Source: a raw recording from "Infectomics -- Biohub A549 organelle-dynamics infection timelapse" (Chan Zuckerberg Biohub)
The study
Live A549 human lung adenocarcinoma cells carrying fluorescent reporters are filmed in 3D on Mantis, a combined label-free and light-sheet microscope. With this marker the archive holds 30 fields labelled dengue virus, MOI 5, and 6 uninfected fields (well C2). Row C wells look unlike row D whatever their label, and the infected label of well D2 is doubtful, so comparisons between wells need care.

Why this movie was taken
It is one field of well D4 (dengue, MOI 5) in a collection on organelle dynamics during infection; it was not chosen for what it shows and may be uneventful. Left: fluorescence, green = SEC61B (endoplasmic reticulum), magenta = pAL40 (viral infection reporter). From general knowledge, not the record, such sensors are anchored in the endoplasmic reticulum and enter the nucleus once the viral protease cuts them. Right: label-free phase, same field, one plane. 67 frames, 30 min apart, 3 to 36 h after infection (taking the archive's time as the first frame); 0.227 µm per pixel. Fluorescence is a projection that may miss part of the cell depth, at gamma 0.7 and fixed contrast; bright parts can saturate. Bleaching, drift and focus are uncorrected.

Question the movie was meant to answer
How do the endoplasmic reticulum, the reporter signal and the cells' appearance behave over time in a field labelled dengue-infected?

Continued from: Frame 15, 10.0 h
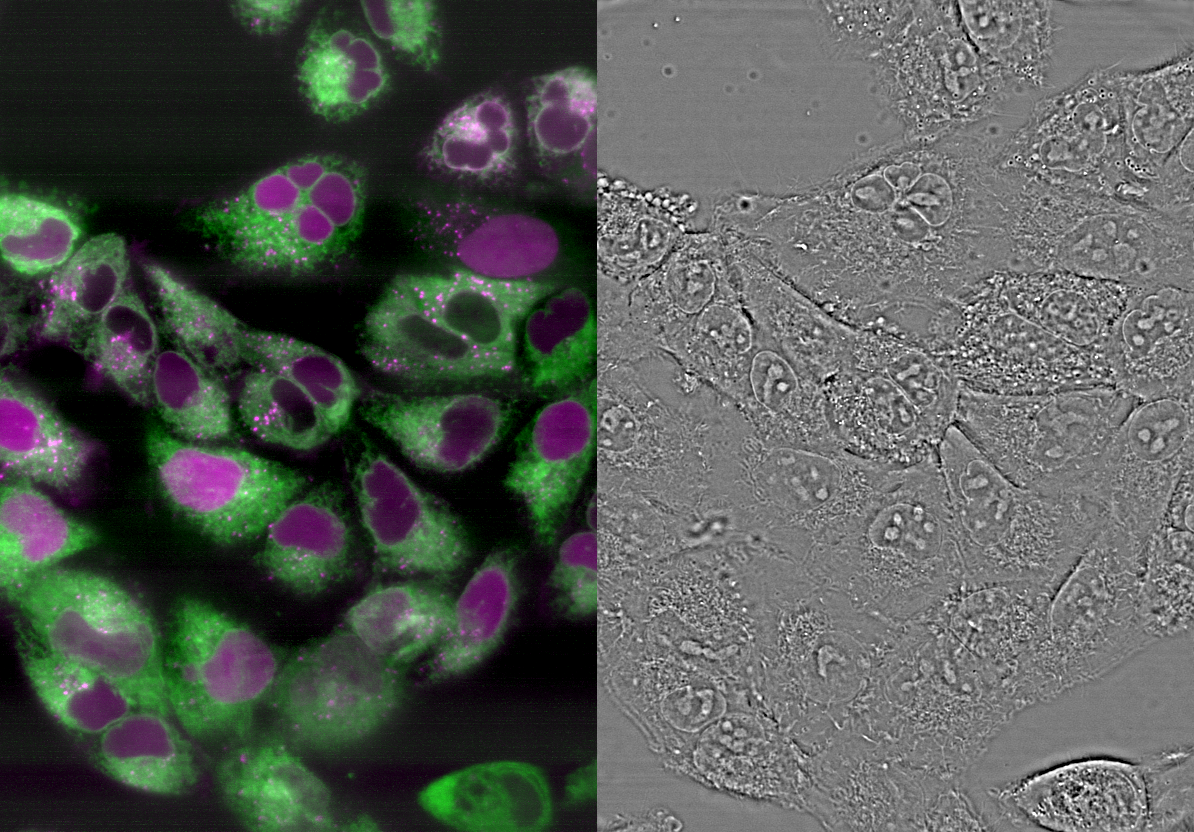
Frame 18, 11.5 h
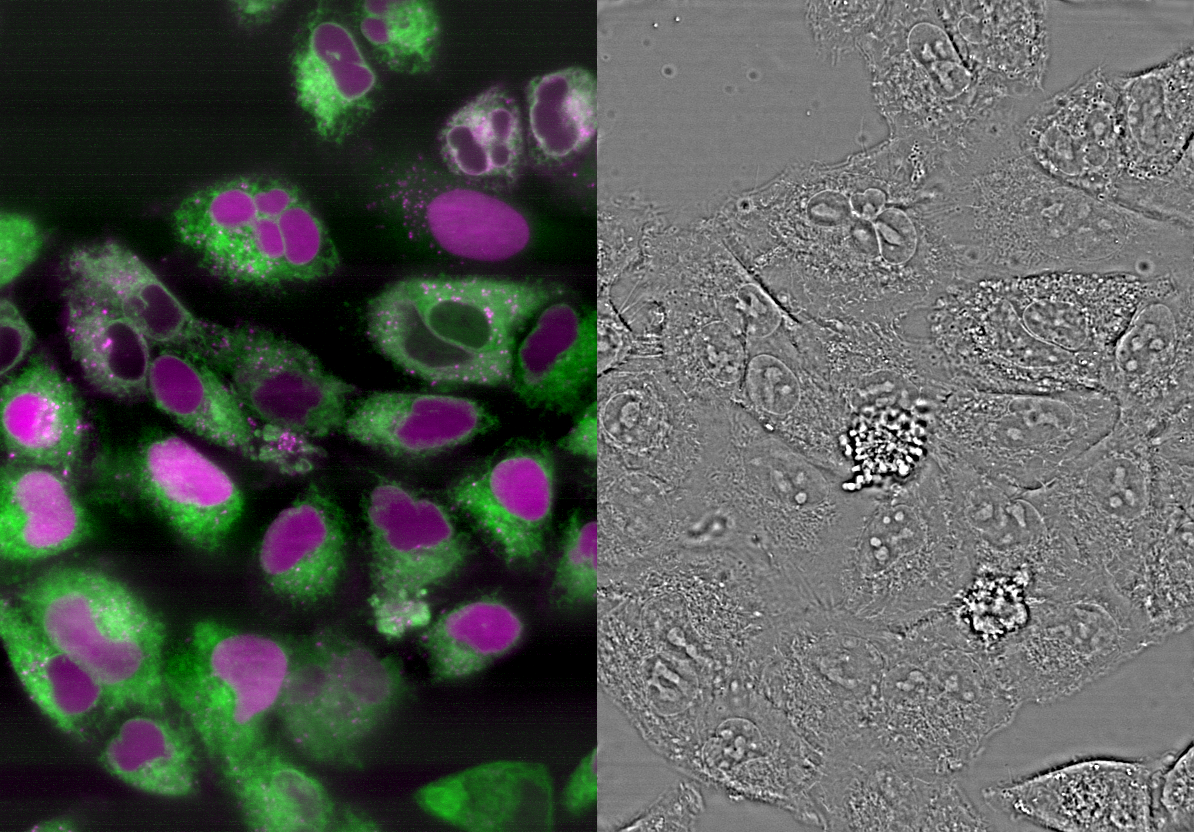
Two recently born cells die while nuclear reporter keeps building in their neighbours. The first, next to the lower free edge, is a daughter of the pointed cell; it rounds and blebs by 10.5 h with its nucleus still visible, then collapses by 11 h. The second, one of the adjoining cells in the middle of the sheet, is a daughter of the cell that rounded at 6 h; it looks intact at 10.5 h but has broken into blebs by 11 h. Both leave compact clusters of vesicles, some ringed by SEC61B, which fits apoptosis. Each dies about 4 h after its division and without strong nuclear reporter, so damage carried out of mitosis is a plausible cause and viral protease activity does not obviously predict death here.

In surviving cells the rise continues and spreads: the cell by the left edge, the brighter sister, the four-compartment nucleus and several nuclei to the right are brighter than at 10 h. In some, cytoplasmic reporter fades relative to SEC61B, favouring release from the ER over rising expression alone. A field of an uninfected well and one of a probably uninfected well, imaged the same way, show no such shift by this time, which makes a general leak unlikely. The granular cell with two dim nuclear areas and several recent daughters still lag, consistent with asynchronous infection.

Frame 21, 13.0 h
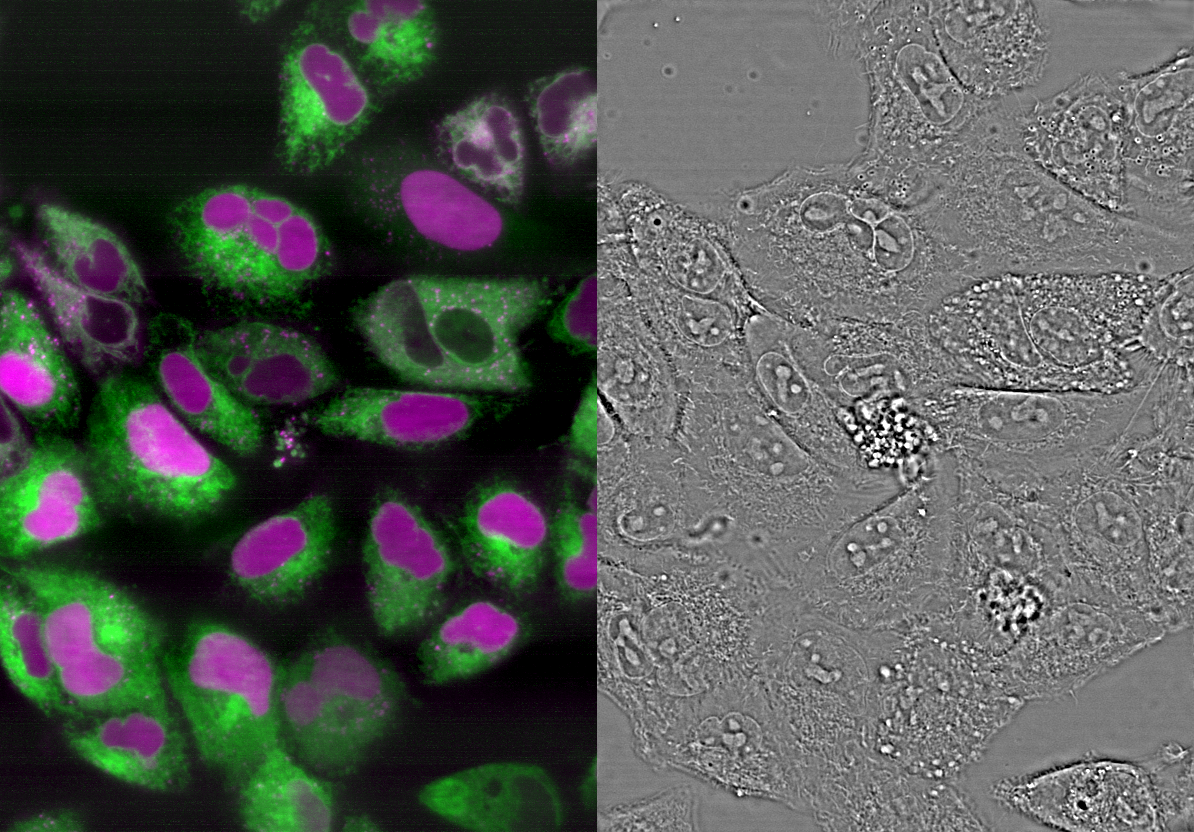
The cells now fall more clearly into two reporter states. In one group the reporter fills the nucleus while the cytoplasm shows mainly SEC61B; in the other, including the paired cells at the left, the granular cell and the lobed cell at upper right, it stays with the ER and puncta, leaving nuclei dim. This fits protein cleavage in some cells and an intact anchor in others, but baseline leak remains possible. The bilobed nucleus near the left edge brightens further, while the central candidate changes little, perhaps because its signal is near saturation.

A slow responder near the lower free edge joins the rise: its nucleus gains reporter as refractile granules build up from 12 h. These could be lipid droplets or vacuoles; a link to infection is only a guess.

Both dead cells lose most or all of their fluorescence although their remains persist in phase, probably through membrane rupture and protein degradation. Surviving cells keep ordinary ER networks, and no new division is clear.

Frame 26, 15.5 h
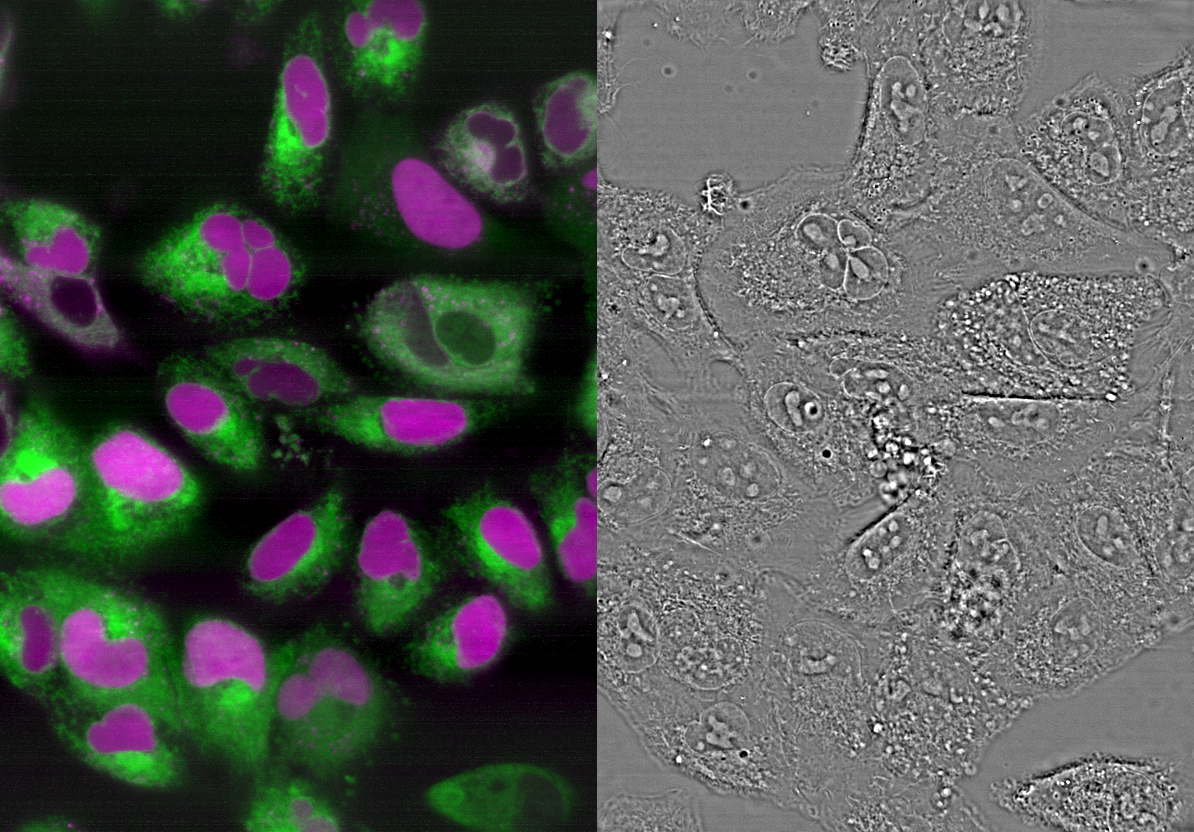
Another cell switches reporter state, this time beside a useful internal comparison. In the upper of the two paired cells at the left, nuclear reporter climbs steadily from 13 to 15.5 h while the cytoplasm loses reporter and leaves mainly SEC61B. Its touching partner keeps reporter on the ER and a dim nucleus. Such a transfer in only one of two neighbours is hard to explain by focus or bleaching and favours cleavage from the ER, although a cell-specific leak remains possible. The granular and lobed upper-right cells still lag.

In several reporter-positive cells, ER gathers into a dense mass beside an indented nucleus, clearest in the cell at the left edge and in one near the lower free edge. Zika virus and dengue virus are known to gather ER into perinuclear replication compartments, in Zika-infected cells from about 16 h (PMC10754076), so the place and time fit; ordinary ER and centrosome repositioning could look similar, and nothing here labels viral RNA.

The dead cells' remains loosen and spread over neighbours; whether neighbours engulf them is unclear. No new division or death is clear.

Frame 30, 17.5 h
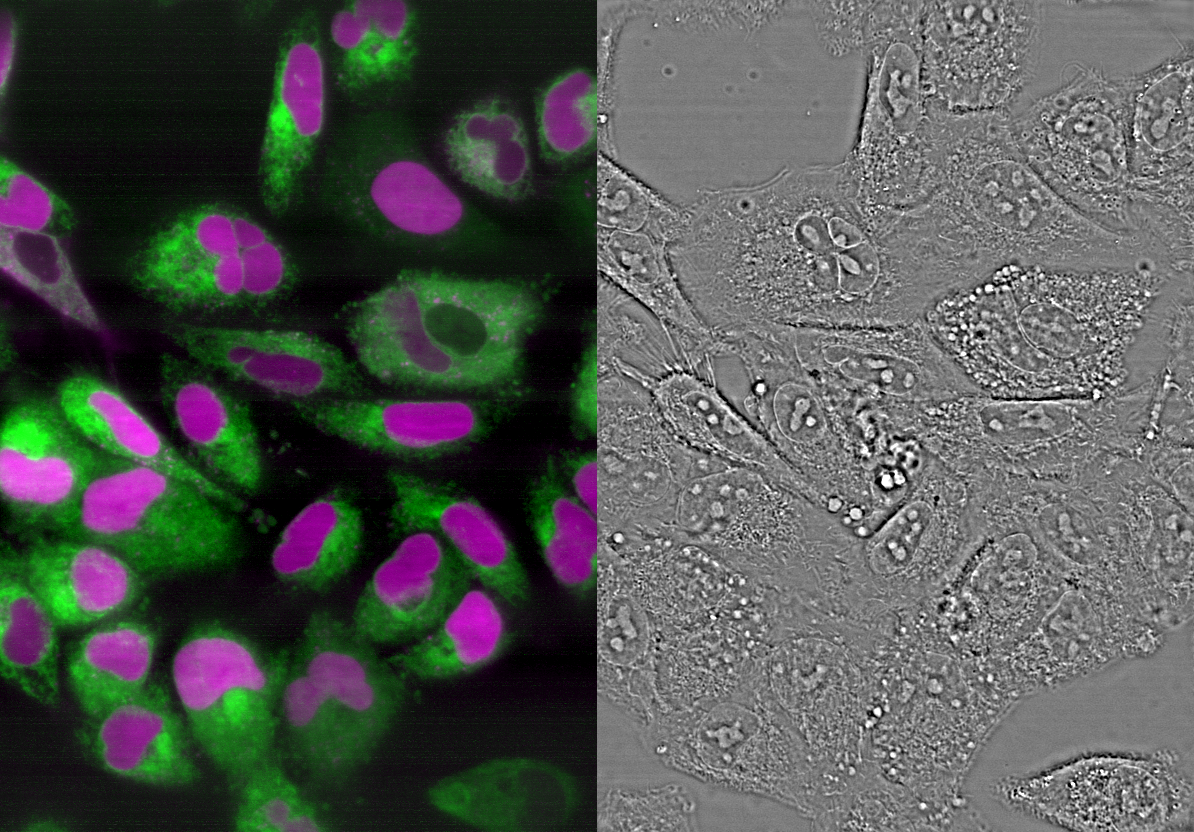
A cell already in the reporter-positive state divides, so whatever released its reporter has not blocked mitosis. The cell near the lower left, whose indented nucleus is full of reporter at 16 h, has lost that nucleus by 16.5 h. Reporter spreads diffusely through the rounded cell, SEC61B-marked strands border a darker area, probably the chromosomes, and the dense ER mass persists to one side. By 17 h there are two compact daughters with small, weak nuclear signals; by 17.5 h both have spread and their nuclei are bright again. This dispersal and quick return fit a pool that is already soluble and is re-imported, rather than fresh cleavage.

A reporter-positive cell crawls in from the left edge after 16 h and squeezes between neighbours, stretching a thin process ahead, so motility also persists.

The paired cell's partner and the granular and lobed cells still hold much reporter on the ER. Their nuclei show at most slight gains, which must persist to count.

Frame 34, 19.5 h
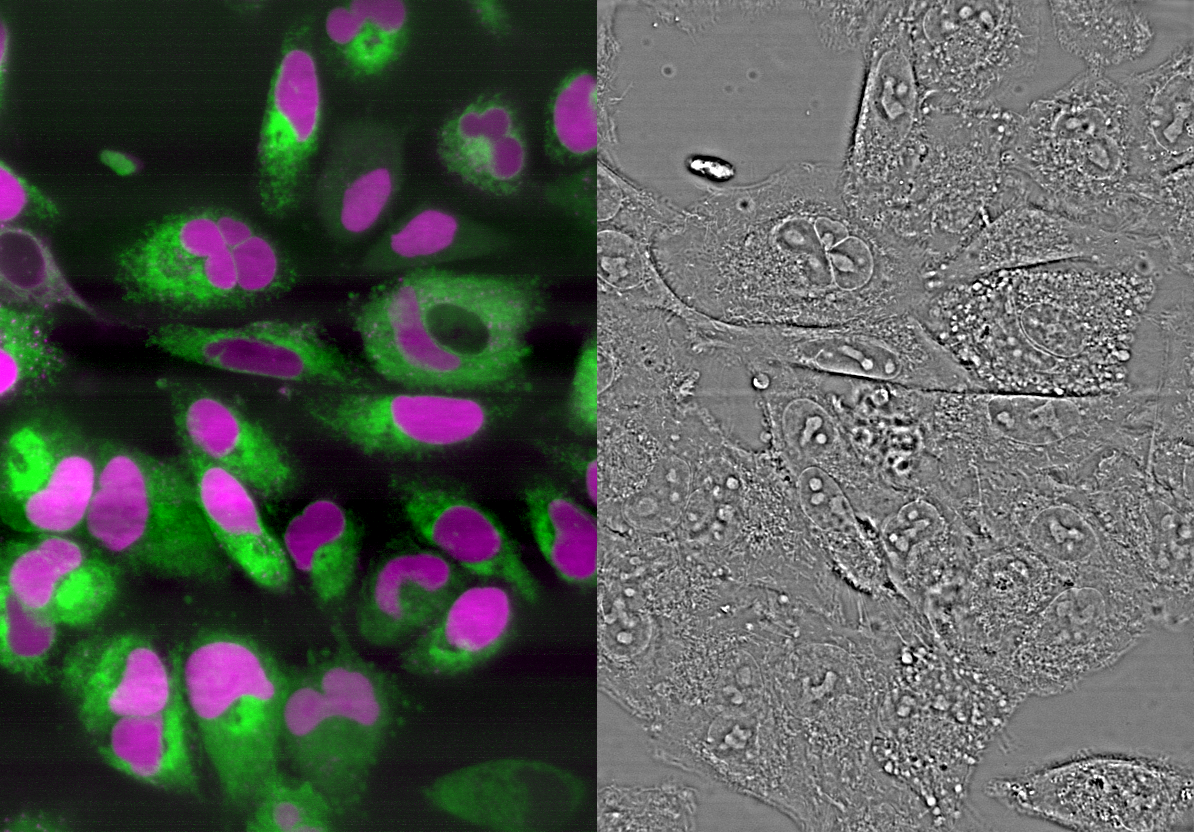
Another reporter-positive cell divides, and two slow responders join the reporter shift. The large ER-poor cell at upper right has an intact nucleus at 18 h; by 18.5 h its envelope has broken down and reporter floods the whole cell. It rounds with condensed bands, probably chromosomes, by 19 h, and two daughters with reporter-filled nuclei are spreading at 19.5 h. Such rapid refilling again fits re-import of an already soluble pool.

In the lobed cell, nuclear reporter rises while the cytoplasm becomes mainly SEC61B. The granular cell gains reporter only in its crescent-shaped compartment; its round one stays reporter-poor and tinted with SEC61B, like the nucleus seen in this cell at 3 h. The round compartment is therefore probably a nucleus that is not receiving reporter, and the crescent may belong to a second, overlapping cell. The paired cell's partner still retains reporter on the ER.

More nuclei become kidney- or C-shaped around juxtanuclear ER, clearest at lower left, and the left-edge ER mass opens into a ring. Virus-driven remodelling is possible, unproven. The crawling cell reverses direction after 19 h, so it remains motile.

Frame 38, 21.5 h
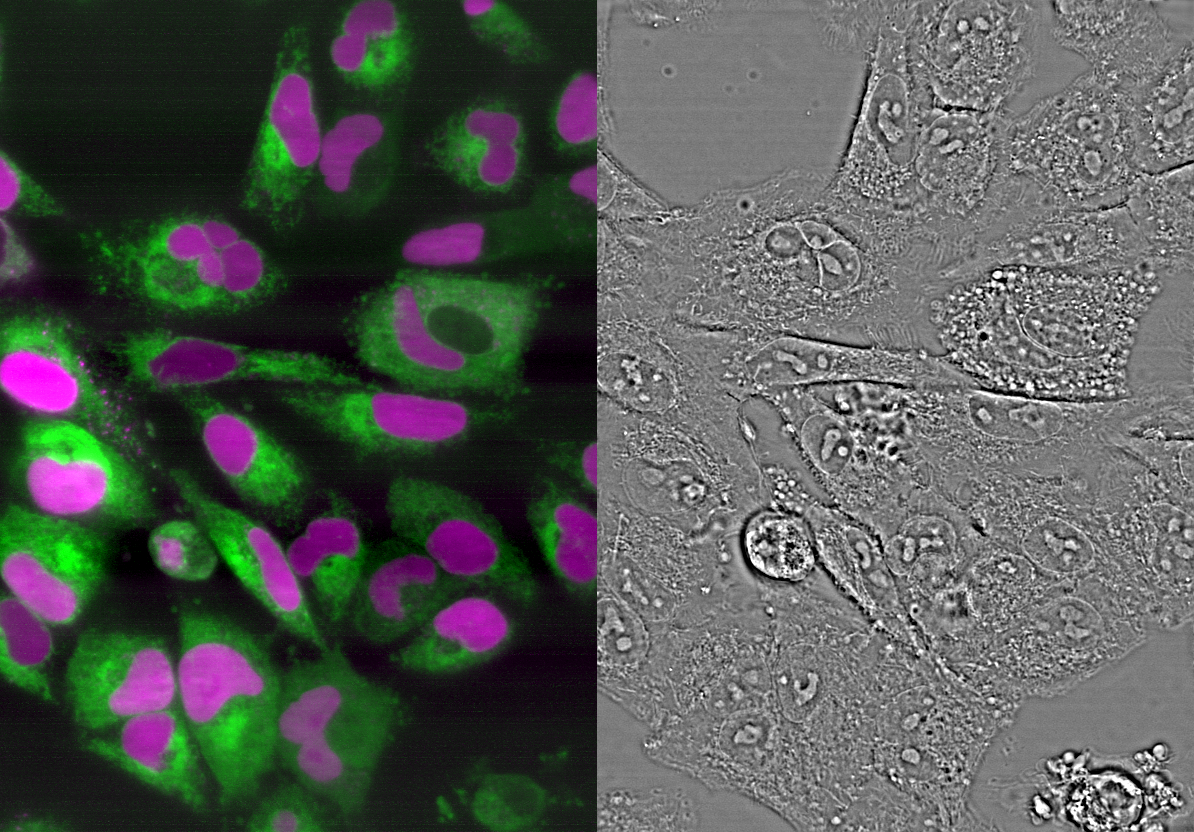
Two cells die, one clearly reporter-positive. That cell, at left centre, is broadly spread at 19.5 h, then shrinks and blebs by 20 h. Its nucleus contracts to a small reporter-containing remnant by 20.5 h, and a rounded body remains at 21.5 h. The isolated cell near the lower right blebs by 20.5 h and then fragments. It has carried very little reporter since 3 h, less than a quarter of the field's average for a similar amount of SEC61B, so its dark nucleus cannot show whether it was infected. Fast shrinkage and blebbing fit apoptosis in both. This is the first clear death of a reporter-positive cell, so virus-induced killing is possible, but the link is still weak.

The elongated neighbour survives and stretches along the vacated space as its nucleus shifts within it, showing continued motility.

The slow responder at the lower free edge shows far fewer refractile granules at 20.5–21 h, but some are back by 21.5 h, while the granular cell keeps its own throughout. A brief dip in one cell could mean movement out of the single phase plane rather than loss, so it is no sign of recovery. The granular cell's round compartment still excludes reporter. No new division is clear.

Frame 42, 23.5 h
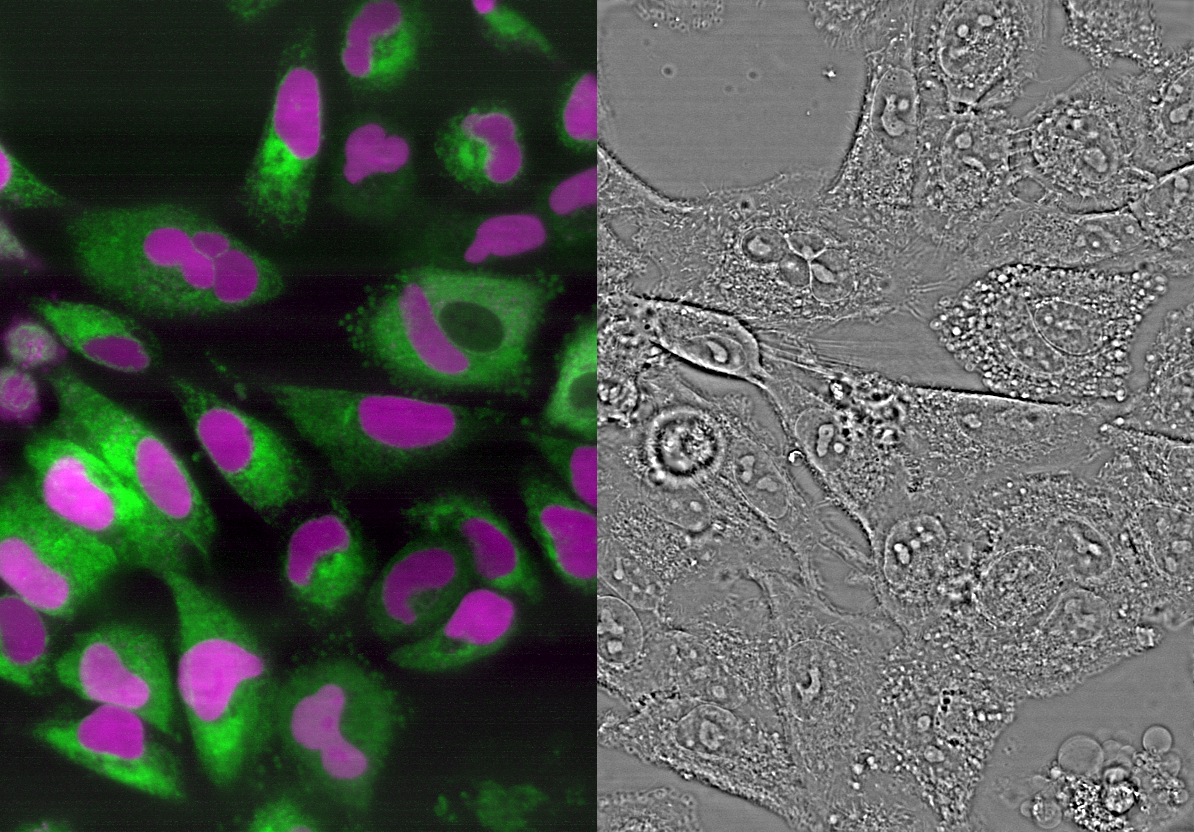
The most reporter-rich cell, at the left edge, abruptly loses its nuclear compartment. Its nucleus is intact at 22.5 h, but by 23 h reporter floods a broad cell body crossed by curled SEC61B-marked strands, as expected if the envelope has broken down. By 23.5 h two small, speckled bodies remain. They could be newly divided daughters, since earlier divisions split this fast, but their size and lack of clear nuclei also fit apoptotic fragments; re-spreading with reporter-filled nuclei would decide.

The elongated cell beside the earlier reporter-positive corpse closes against its neighbour. Above it, the spindle-shaped cell keeps its long process until 23 h, then contracts by 23.5 h, leaving thin fibres and a gap. The corpse's fluorescence is no longer seen by 22.5 h, yet its rounded body persists in phase and shifts the same way as the elongated cell. It may be sticking to living cells and riding above the imaged depth, so lost signal need not mean a burst membrane. The isolated cell's remains, by contrast, swell into clear vesicles, consistent with late membrane failure.

Elsewhere reporter stays nuclear, and the granular cell's round compartment still excludes it.

